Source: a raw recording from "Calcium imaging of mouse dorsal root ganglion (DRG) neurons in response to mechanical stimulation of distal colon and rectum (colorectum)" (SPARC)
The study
The authors keep the ganglia connected to the distal colon and rectum ex vivo, stimulate the gut mechanically and then chemically, and map which sensory neurons respond and where they lie.

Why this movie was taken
It is one of many recordings covering ganglia, stimuli and mice, not chosen for what it shows. It films an L6 ganglion of a male mouse, 26.4 weeks old, in the zymosan group (not explained in the record). The file name suggests graded colorectal distension (steps from 15 to 60 mmHg), but this is not certain; onset times are not recorded. VGLUT2 sensory neurons express GCaMP6f, brighter when calcium rises. Only a small share of a ganglion's neurons serve the colon. Top: widefield fluorescence, reduced in size. Bottom: the same field, aligned, showing each spot's rise over its baseline relative to its surroundings (black none, white 4%), lightly smoothed. It hides changes shared by the whole field; movement, focus shifts or debris can also light it up, and rings or crescents are probably dust. 175 frames, one kept in 12, span about 35 s, so brief events can be missed. Scale not recorded.

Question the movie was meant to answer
Do any neurons in this ganglion change their calcium signal during the stimulus, and if so, which and when?

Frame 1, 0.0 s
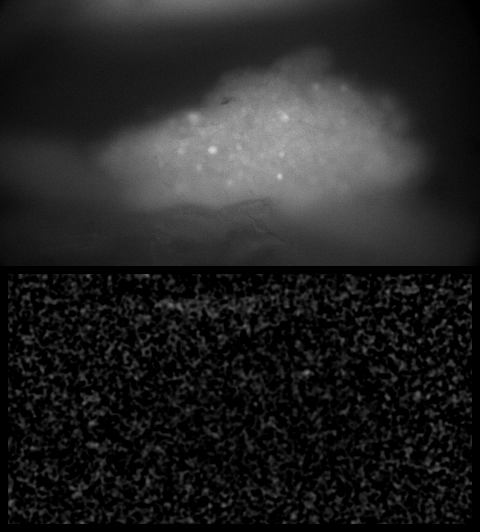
An L6 dorsal root ganglion holds the cell bodies of sensory neurons, each sending one axon branch to the periphery and another to the spinal cord. A minority innervate the distal colon and rectum. When the gut wall stretches, mechanically gated channels in their endings depolarize the membrane; if threshold is reached, action potentials travel along the axon and can invade the soma, where voltage-gated channels admit calcium. GCaMP6f in the VGLUT2 neurons reports that calcium, rising quickly but decaying over a second or so, so firing should appear as a soma-sized flash or plateau. The probable stimulus, graded distension, would distinguish low- from high-threshold afferents.

For now the ganglion looks quiet. A handful of round somata stand out from the hazy glow of the many out-of-focus neurons and axons, but steady brightness may reflect more GCaMP, higher resting calcium, or a shallower position, and does not mark them as colonic or active. Those bright cells show no clear rise over baseline. One faint spot in the upper middle of the ganglion stands slightly above the noise, too weak to call a response from one frame. The diffuse band beyond the ganglion's upper edge lies outside the cell bodies, so it is unlikely to be neuronal firing.

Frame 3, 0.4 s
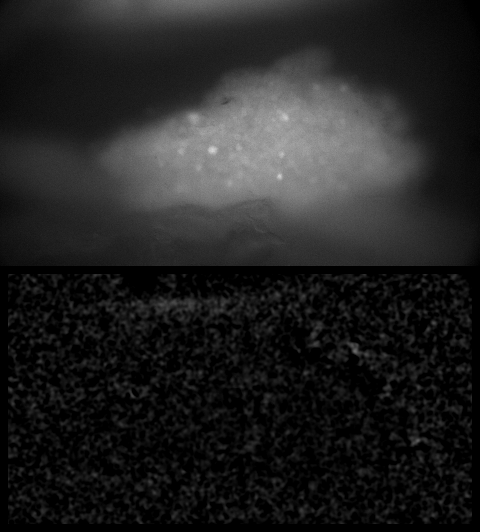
The neurons still give no convincing calcium response, and the ganglion as a whole is holding still. The faint upper-middle spot persists at 0.2 s and has nearly faded by 0.4 s. A weakly active soma could do that, but a rise this small and brief is not enough to claim firing.

The new weak signals at 0.4 s are irregular streaks along the ganglion's upper-right and right margin, some beside dark areas. One lies just off a bright soma near that edge rather than filling it. Calcium entering a firing neuron should light its whole cell body, so a small local movement at that margin, probably of loose surface tissue or of something drifting over it, fits better. The somata there keep their sharpness and the rest of the ganglion stays in place, so neither a tilt nor a change of focus is needed, and nothing here marks the onset of distension. The brightest somata elsewhere remain steady.

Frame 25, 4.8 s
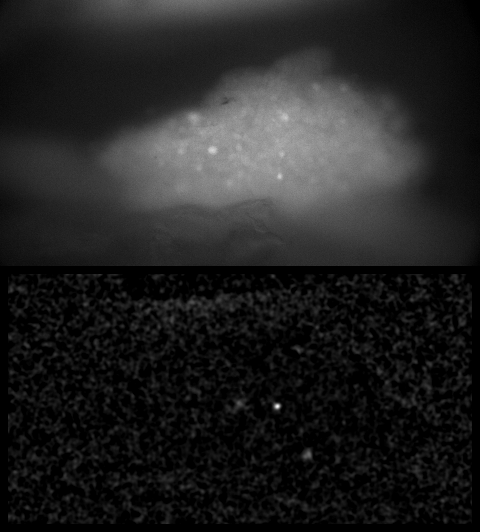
Individual sensory neurons are now firing, one after another. Compact, soma-sized calcium rises appear while the surrounding tissue stays steady, unlike the earlier irregular motion streaks. A neuron in the upper, right-of-centre part of the ganglion leads, rising by 1.2 s, peaking near 2.2 to 2.4 s and silent again by 3.4 s. Two more start together at about 2.2 s: a small cell left of centre, which peaks first at about 2.8 s and then gives a weaker second rise near 3.8 s, and a lower neuron, which builds to a strong peak at 3.6 to 3.8 s and is fading now. A central neuron starts near 3.0 s, reaches a first peak at about 4.0 s and is still raised. A soma just above the small cell also peaks near 4.0 s and has nearly recovered.

Several of these cells were inconspicuous at rest, so resting brightness did not predict activity. Most rises last roughly one to three seconds, which suggests short spike bursts followed by calcium clearance. Afferents with different stretch thresholds could be recruited in such a staggered order, but the ganglion does not move during these seconds and nothing marks a pressure change, so ongoing spontaneous firing is at least as likely.

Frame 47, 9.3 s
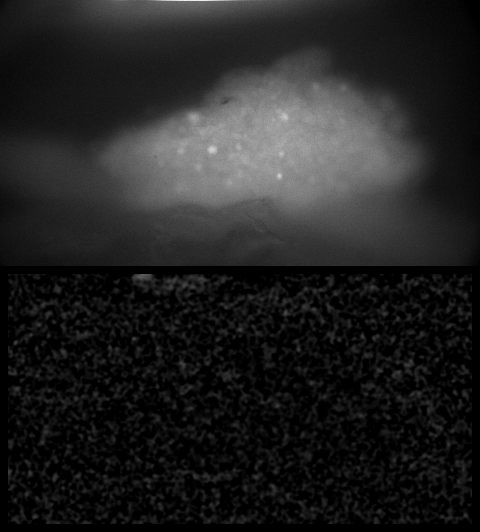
One central sensory neuron dominates this interval, while a different cell in the upper right of the ganglion begins to fire weakly. The central neuron's calcium dips at about 5.0 s, is strong again at 5.6 and 6.2 s, dips at 7.2 s, partly recovers at 7.8 s, then fades from 8.4 s and is almost gone by 9.3 s. Nearly six seconds of raised calcium since 3.4 s probably needs repeated spiking, since one burst should clear within one to two seconds in these somata (PMC6513768); the dips and rebounds suggest firing slowed and then resumed.

The upper-right neuron was flat until about 6.8 s. It then gives two small, soma-sized rises, peaking at 7.4 and 8.6 s, probably a few spikes each. A compact spot near the upper-left edge is also raised at about 7.4 and 8.2 s. The lower neuron fires a short second burst near 8.4 s, and the small cell left of centre gives weak rises near 7.0 and 8.6 s.

The long central discharge could mark a slowly adapting stretch afferent, but it began before the upper-right cell and ends while others fire, so these neurons need not share one stimulus. The patch at the field's top edge lies outside the ganglion, so it is not neuronal.

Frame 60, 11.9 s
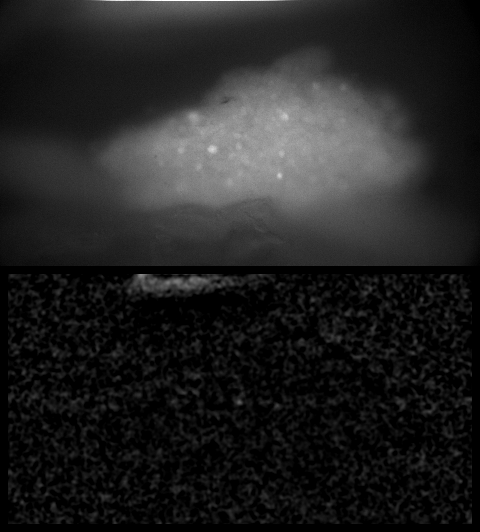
A second, weaker round of firing passes through the central ganglion, in the same places as before. The central neuron's calcium rises sharply by 10.5 s, peaks near 10.7 s, falls at 11.1 s, is faint at 11.5 s and has nearly disappeared by 11.9 s. Two somata to its left are weakly raised as well: the lower one is clearest at 11.3 to 11.5 s and then silent, and the upper one still shows a small rise at 11.9 s. The central discharge is now brief, although it comes from the same site, so its earlier plateau was not a fixed adaptation type.

The upper-right neuron gives two more faint rises, near 9.9 and 10.7 s, and is silent by 11.5 s, so its weak activity since about 6.9 s has lasted some four and a half seconds.

Recurrence in near neighbours after about seven seconds could reflect a shared drive, perhaps a pressure step, but independent spontaneous bursts could coincide. The lower neuron stays silent. A diffuse upper patch at 10.1 s is too brief and irregular to call firing. The strengthening band beyond the ganglion probably reflects slow tissue movement.

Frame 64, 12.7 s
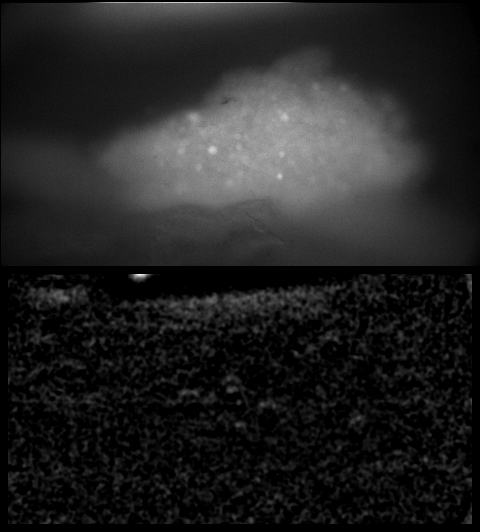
One small sensory neuron is finishing a weak discharge, and then the ganglion itself moves. The upper of the two neurons left of centre holds a faint calcium rise that is clearest at 12.1 to 12.3 s and has mostly faded by 12.5 s. Counting from its first faint signal in this round, this lasts about two seconds, so it probably reflects a few spikes followed by calcium clearance. The central and lower neurons stay silent, so the second round of firing appears to have ended.

At 12.7 s several weak patches, a thin line and neighbouring dark areas appear together across the middle of the ganglion, just as the tissue shifts abruptly. The somata keep their sharpness, so the ganglion has slid sideways rather than moved out of focus. That pattern fits displacement better than many neurons firing at once, although a small real response could be hidden in it. A tug passed along the attached nerve, perhaps from gut movement or a pressure change, is possible, but the frames cannot identify its source.

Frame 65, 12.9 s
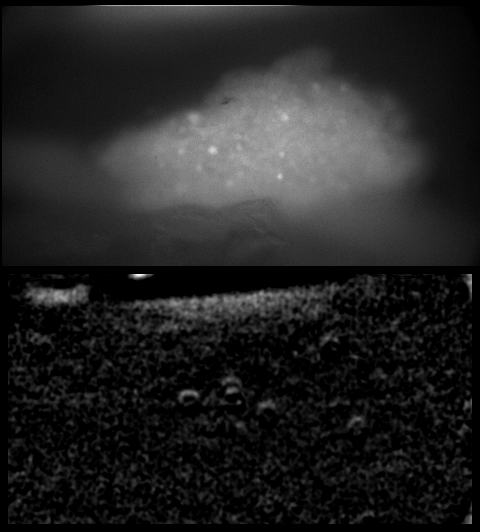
The ganglion is still being displaced, and no sensory neuron shows a convincing new burst of firing. The aligned tissue stays in register while the border of the field slips further, so the whole ganglion has moved as one piece over about 0.2 s. The weak patches have sharpened into crescents, all raised above and dark below, and none fills a visible soma. Calcium entry would brighten whole cell bodies independently, whereas fixed dust shadows crossing moving tissue would produce this shared orientation. Most of the mid-ganglion patches seen at 12.7 s were therefore probably dust.

The bright somata hold steady and the second round of firing has not resumed, although a small rise beneath a crescent could be missed.

The pull may come along the attached nerve from gut movement or a pressure step, but movement alone cannot time the distension. The strengthening band lies beyond the ganglion and fits the same displacement.

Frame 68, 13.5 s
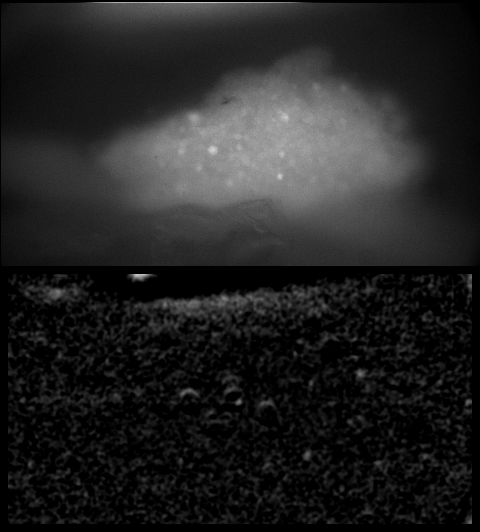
Two sensory neurons begin to fire as the ganglion settles back toward its earlier position. One is the upper-right cell that fired weakly from about 6.9 to 11.3 s. The other is the lower neuron, right of centre, at the same spot as its bursts near 3.8 and 8.4 s. Both start by about 13.1 to 13.3 s and are compact, soma-sized calcium rises by 13.5 s. Unlike the crescents, these spots have no paired dark side, and they strengthen while the motion-linked signals weaken, so early spike bursts explain them better than displacement. Neither is the neuron that opened the first round, which lies between the two in the upper ganglion and stays silent.

The field border slips back and the band beyond the ganglion fades, so whatever pulled the tissue is easing. Firing within about 0.4 s of the pull, and some 6.2 s after the upper-right cell first became active, could mean that a pressure change both tugged the nerve and stretched afferent endings, but one coincidence cannot establish it. The central neuron remains silent. A tiny spot beside one crescent lies where the upper of the two left-of-centre neurons was raised at 12.1 s, so that cell may still be weakly active.

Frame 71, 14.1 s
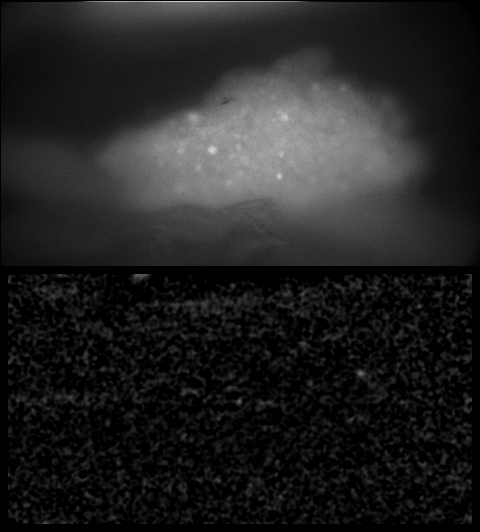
Of the two neurons that started firing, only the upper-right one continues as the ganglion settles. Its soma-sized calcium rise is weaker at 13.7 and 13.9 s but recovers by 14.1 s, when the motion-linked crescents and the band beyond the ganglion have nearly gone. Outlasting the displacement favours real calcium entry, probably a few spikes or low-rate firing rather than a strong burst.

The lower neuron's rise fades by 13.7 s and is lost by 13.9 s. Its location and time course resemble that cell's small burst near 8.4 s, when the tissue was still, and the neighbouring somata keep their focus through the recoil, so one or a few spikes remain the best reading.

The tiny spot beside one crescent has become separable: it remains compact as the crescent dissolves, at the site of the upper neuron left of centre, so it is probably continued weak activity in that cell. The central neuron stays silent, so this tug on the tissue did not recruit the earlier group strongly.

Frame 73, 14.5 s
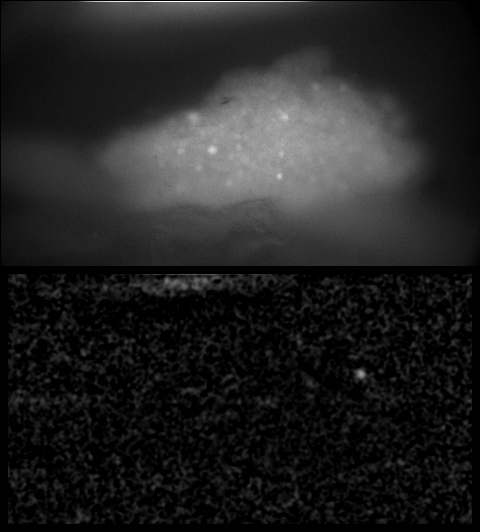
The upper-right sensory neuron is firing again or faster, and it is now the only clearly active cell in the ganglion. Its calcium rise is stronger at 14.3 s and becomes a bright, compact spot by 14.5 s, just over a second after it reappeared. Calcium left over from a single early burst should be decaying by now, so new spikes must be adding to it faster than the cell clears it. The crescents stay faint while this signal grows, so displacement is an even poorer explanation. It is already larger than the same cell's weak rises between 6.9 and 11.3 s. The neuron does not stand out at rest, like several of the earlier responders.

The small spot left of centre, probably the upper of the two neurons there, weakens at 14.3 s and is lost in the noise by 14.5 s. The central and lower neurons are silent. The upper-right afferent may be answering sustained or rising gut tension that the others do not register, but ongoing spontaneous firing fits too. The band that returns at the field's top edge lies outside the ganglion and suggests slight renewed movement.

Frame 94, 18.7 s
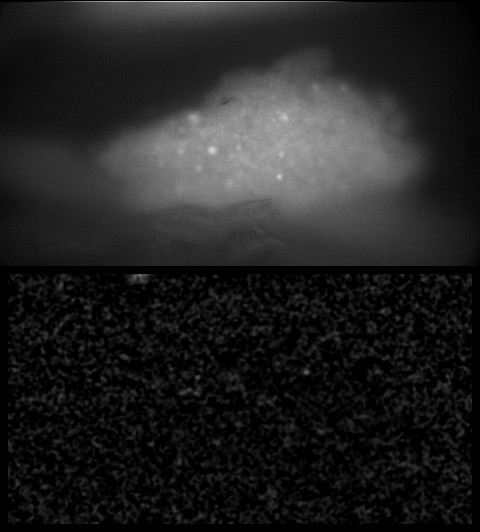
The upper-right sensory neuron keeps firing and is joined by a second cell before both fall silent. Its calcium peaks near 14.9 s, stays high through 16.1 s, weakens by 16.5 s and is only a faint, broad patch at 17.3 s. Raised calcium from 13.1 to about 17.5 s again suggests repeated spiking, so the central neuron is not the only one capable of a long discharge.

The second neuron, near the ganglion's upper edge right of centre, gives a small first rise at about 14.7 to 15.1 s, then a stronger one from 15.9 to 17.3 s, and is gone by 18.1 s. It lies well away from the cell that opened the first round, so it is a new responder. Joining more than a second after its neighbour, while both stop within about half a second of each other, would suit a higher threshold to a shared gut tension, although independent spontaneous firing is possible.

The band outside the ganglion outlasts both discharges and largely disappears by 18.7 s. A tiny spot in the upper ganglion at 18.5 to 18.7 s sits exactly on the neuron that opened the first round, so it is probably a very small burst there.

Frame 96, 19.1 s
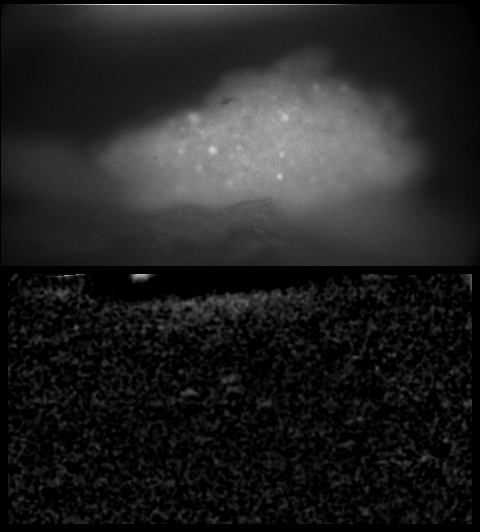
The ganglion is being displaced again while its sensory neurons stay quiet, so the easing seen at 18.7 s was only a pause. The field border slips further by 19.1 s, while the aligned somata keep their arrangement, so the tissue is moving largely as one piece. The band above the ganglion returns with a dark zone beside it, and faint crescents reappear left of centre in the ganglion, as in the shift at 12.7 to 12.9 s; neither has the form of a firing soma.

The tiny upper spot fades by 18.9 s, as one or a few spikes in the neuron that opened the first round could do. The upper-right, upper-edge, central and lower neurons show no clear calcium rise.

This pull comes about six seconds after the earlier one. In this laboratory's published preparation the colorectum is distended in 5 s pressure steps and the bath contains nifedipine, which should suppress muscle contraction (PMC6513768), so if this recording used the same protocol a pressure change reaching the ganglion through its nerve is likelier than a gut contraction. Bath flow could also move it. So far, this tug has not itself excited the cells visibly.

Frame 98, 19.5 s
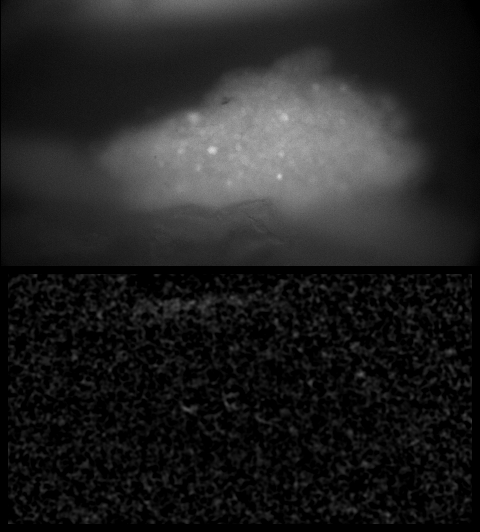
The ganglion swings the other way after the tug, and the upper-right sensory neuron is probably starting to fire. The border of the field returns at 19.3 s, when the crescents nearly vanish. By 19.5 s they reappear left of centre on the opposite, lower side, with a third curved streak near the centre. Fixed dust shadows would flip sides like this if the tissue moved past its reference position, perhaps with some sideways motion. None of these marks fills a soma. The band above the ganglion weakens over the same frames, which supports displacement as its source.

The reversal takes no more than about 0.2 s. It could be a release of tension along the attached nerve or the start of a new pull in the other direction; two frames cannot tell a recoil from a held shift.

A compact spot at the site of the upper-right neuron appears faintly at 19.3 s and is a little stronger at 19.5 s. It rises within about 0.2 s of the reversal, much as this cell fired soon after the earlier tug, so a new spike burst is more likely than motion alone, although it is still weak. The upper-edge site is also slightly raised. The central and lower neurons remain silent.

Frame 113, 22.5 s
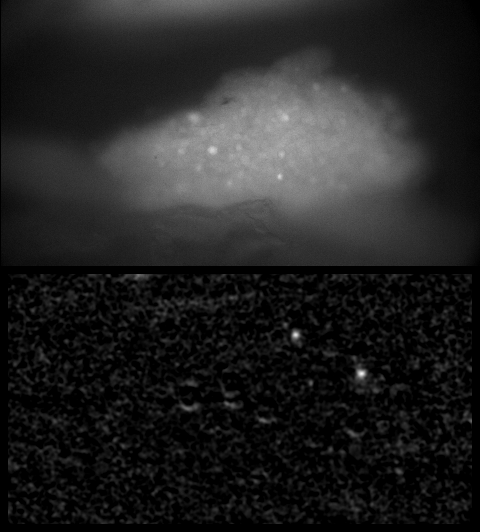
Two sensory neurons are now firing together for about three seconds, the same upper-right and upper-edge cells that overlapped earlier. The upper-right cell's calcium climbs through 20.9 s, dips at 21.5 s and is strong again by 22.5 s. The upper-edge neuron appears by 19.9 to 20.1 s, rises to a peak around 21.5 to 22.1 s and is slightly weaker at 22.5 s. One dips while the other rises, so each soma is probably following its own spike train, and shared motion cannot explain both. Both signals are larger than in their discharge between 13.1 and 18 s.

The lower-side crescents persist throughout, so the ganglion has held a slightly new position since 19.3 s. Sustained displacement with paired, prolonged firing fits a held rise in gut pressure better than a bath pulse. The upper-right cell has now started at about 6.9, 13.1 and 19.3 s; that regular spacing, with each response stronger than the last, is what rising pressure steps would produce and is hard to get from independent spontaneous firing.

A brief rise at 21.5 s marks the neuron that opened the first round. A faint spot just below it follows the displacement and is probably not a neuron. The central and lower neurons are silent.

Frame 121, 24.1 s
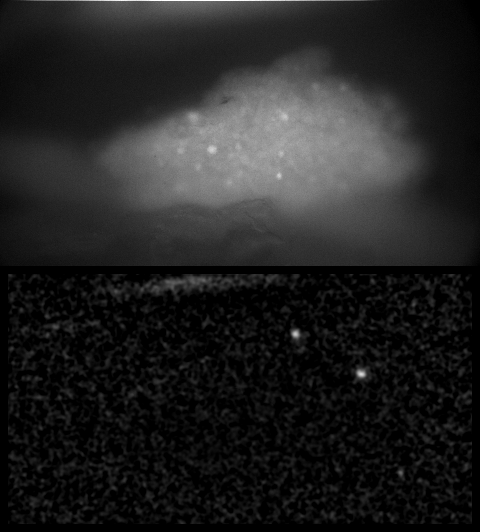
The two sensory neurons in the upper right of the ganglion and near its upper edge keep firing through the held displacement and begin to dim just as it ends. The upper-edge cell's calcium sags at 23.1 to 23.3 s, recovers by 23.5 to 23.9 s and eases by 24.1 s. The upper-right cell stays strong until 23.9 s and has dropped by about a quarter at 24.1 s. Signals sustained for at least four seconds, with a rebound in one cell, need continuing spikes that replenish calcium as it is cleared.

The lower-side crescents fade at 23.9 s and vanish by 24.1 s as the field border and outside band shift, so the ganglion held its new position for a little under five seconds. Calcium still in the somata at this moment does not show that spiking outlasts the displacement, because the indicator needs time to fall after firing stops. The small simultaneous drop in both cells is what would be expected if their drive ended with the release.

The faint spot near the pair that follows the displacement is lost by 23.9 s. Another persists near the ganglion's lower-right margin, too weak and too peripheral to call a neuron. The central and lower neurons remain silent.

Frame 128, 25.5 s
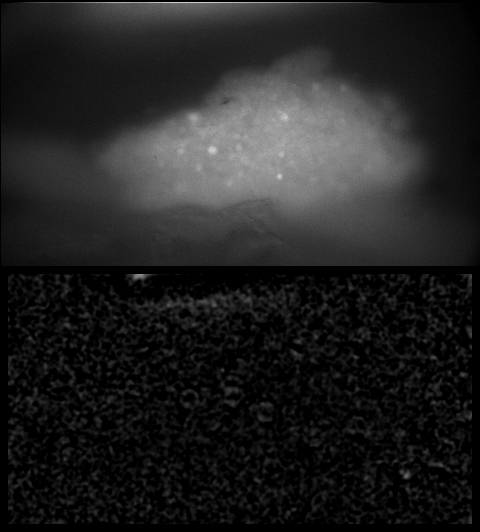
The paired discharge ends almost in unison: the upper-right and upper-edge neurons dim side by side at 24.3 and 24.5 s and are silent by 24.9 to 25.1 s. A smooth fall over about half a second fits calcium clearance after both cells stopped spiking near 24.0 s, just as the held displacement ended. Shared loss of gut stretch explains this better than two independent spontaneous bursts stopping together.

By 25.5 s the ganglion is tugged again: the field border slips, and faint rings and crescents, probably dust, appear left of centre and near the centre. Tugs near 12.9, 19.1 and 25.5 s are about 6.3 s apart, and upper-right firing followed each of the first two within about 0.4 s. Five seconds of held displacement and firing followed by a gap of about 1.4 s matches a series of 5 s pressure steps (PMC6513768) more closely than a spontaneous contraction rhythm, and in that preparation nifedipine in the bath should suppress contraction.

The lower-right marginal spot hovers near the noise and is unconvincing as a neuron.

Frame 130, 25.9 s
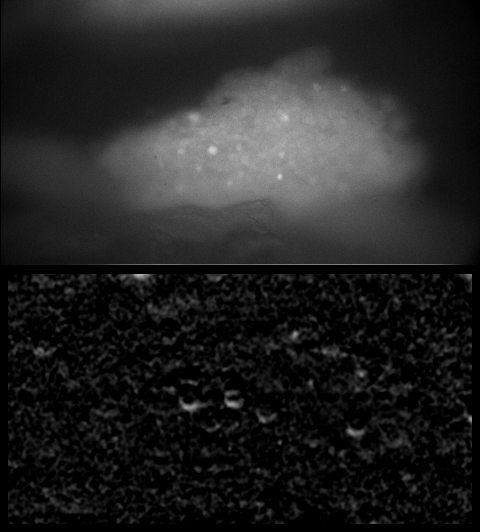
The ganglion swings past its reference position again, and the two paired sensory neurons start to fire as it does. The field border slips the opposite way by 25.7 s, and the faint rings become lower-side crescents that sharpen by 25.9 s. This repeats the reversal near 19.3 s and fits dust shadows over displaced tissue.

Two compact spots without a paired dark side rise at 25.7 s and are clearer by 25.9 s, at the sites of the upper-edge and upper-right neurons. Both were silent at 25.3 to 25.5 s, so they begin together, within about 0.2 s of the reversal. The upper-right cell's starts are now about 6.2 to 6.4 s apart, four in all counting the weak one near 6.9 s. A stepped distension that pulls the nerve and stretches the endings at the same moment would explain both the movement and the firing. The hazy streak between the spots lies near resting-bright somata, so displacement probably explains it.

The lower-right marginal spot is unchanged through the swing and remains unconfirmed. The central and lower neurons stay silent.

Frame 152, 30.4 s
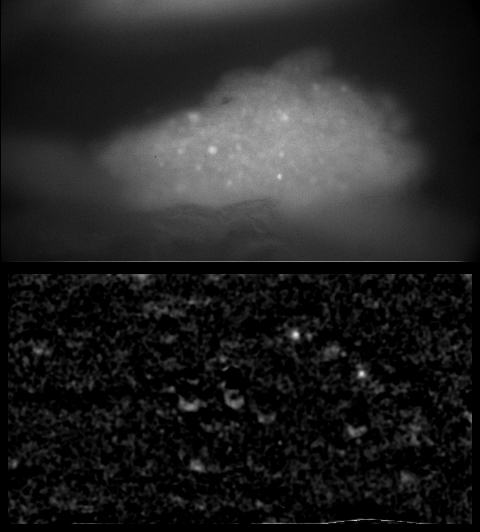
The upper-edge and upper-right neurons fire together for a third time. Both calcium rises are strong by 26.8 s. The upper-edge cell then dips at about 27.6 s and recovers by 28.6 s, while the upper-right cell stays bright until about 30.0 s and weakens by 30.4 s. Over four seconds of raised calcium needs continued spiking, and the opposite changes show that each cell keeps its own firing pattern. A weaker rise immediately beside the upper-edge neuron, present from about 27.3 s, is probably a neighbouring soma recruited only now.

The lower-side crescents persist too, larger than before, so the ganglion is again held displaced while these afferents discharge, as between 19.3 and 23.9 s. That repetition, with a larger shift and an extra cell, favours a fourth and strongest step of gut pressure over spontaneous firing.

Brief bursts also return in two first-round cells: the lower neuron, from about 28.0 to 29.8 s with a peak at 29.0 s, and the small lower cell left of centre, which peaks near 29.2 s. They start two to three seconds into the displacement, so their link to it is weak. The hazy patch between the pair fades with the crescents and probably reflects displacement. A new spot near the lower margin at 30.4 s is unconfirmed.

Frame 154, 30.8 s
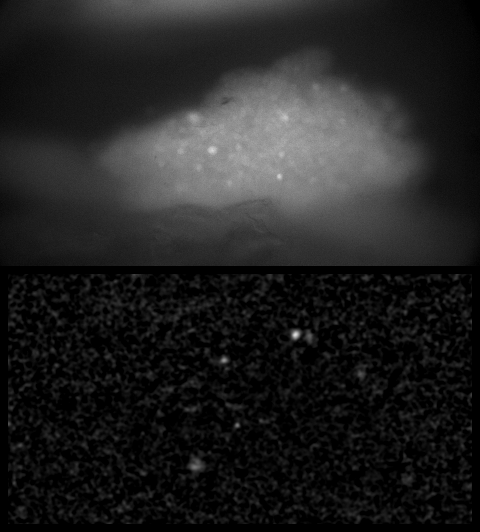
The ganglion is released from its held displacement after just under five seconds, and the firing pattern shifts between neurons. The field border returns and the crescents dissolve by 30.8 s. The upper-right neuron fades smoothly over the same 0.4 s, as expected if its spiking has slowed or stopped and calcium is being cleared. The upper-edge neuron stays bright, so it is probably still firing; unlike the end of the previous paired discharge, the two are not falling together, which suggests different adaptation or after-discharge rather than one shared switch.

Other cells are active as well. The fainter soma beside the upper-edge neuron is at its clearest at 30.6 s and still raised. A compact spot near the upper-left edge strengthens as the crescents fade; it lies close to a dark speck, but it is at the same spot as a small rise near 7.4 s, when the tissue was still, so it is probably a neuron. The small lower cell left of centre, which burst near 29.2 s, is rising again. The lower-margin spot unconfirmed at 30.4 s also outlasts the displacement, making weak firing there more plausible.

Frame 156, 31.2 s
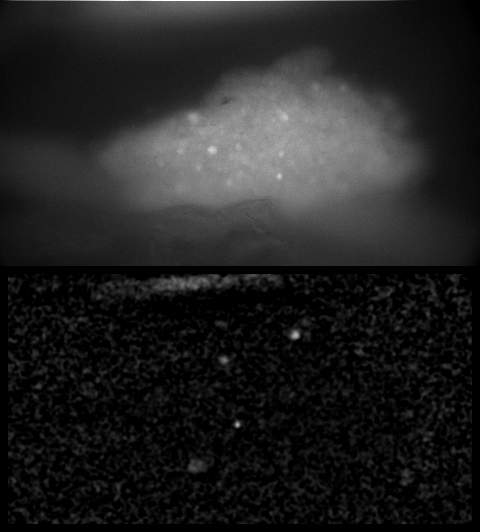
The third paired discharge is ending, but the two neurons leave it separately. The upper-right neuron's calcium sinks into the noise by 31.0 to 31.2 s, while the upper-edge cell dims only modestly and is still clearly raised at 31.2 s, so its spiking has probably continued past the release or only just stopped. The soma beside it fades almost completely, consistent with its firing having ended.

The small lower cell left of centre strengthens at 31.0 and again at 31.2 s while the others fade. It stays compact with no crescent beside it, and this is the same site as its burst near 29.2 s, so it is firing again, now with the tissue released. Its activity therefore does not follow the displacement as the pair's does.

The border slip and the returning band outside the ganglion indicate further displacement, probably continued release, as near 24.1 s. The upper-left spot persists without change as the tissue moves, which supports a firing soma over a motion signal from the nearby speck. The broad lower-margin patch is fading at the tissue boundary and is not secure as a neuron.

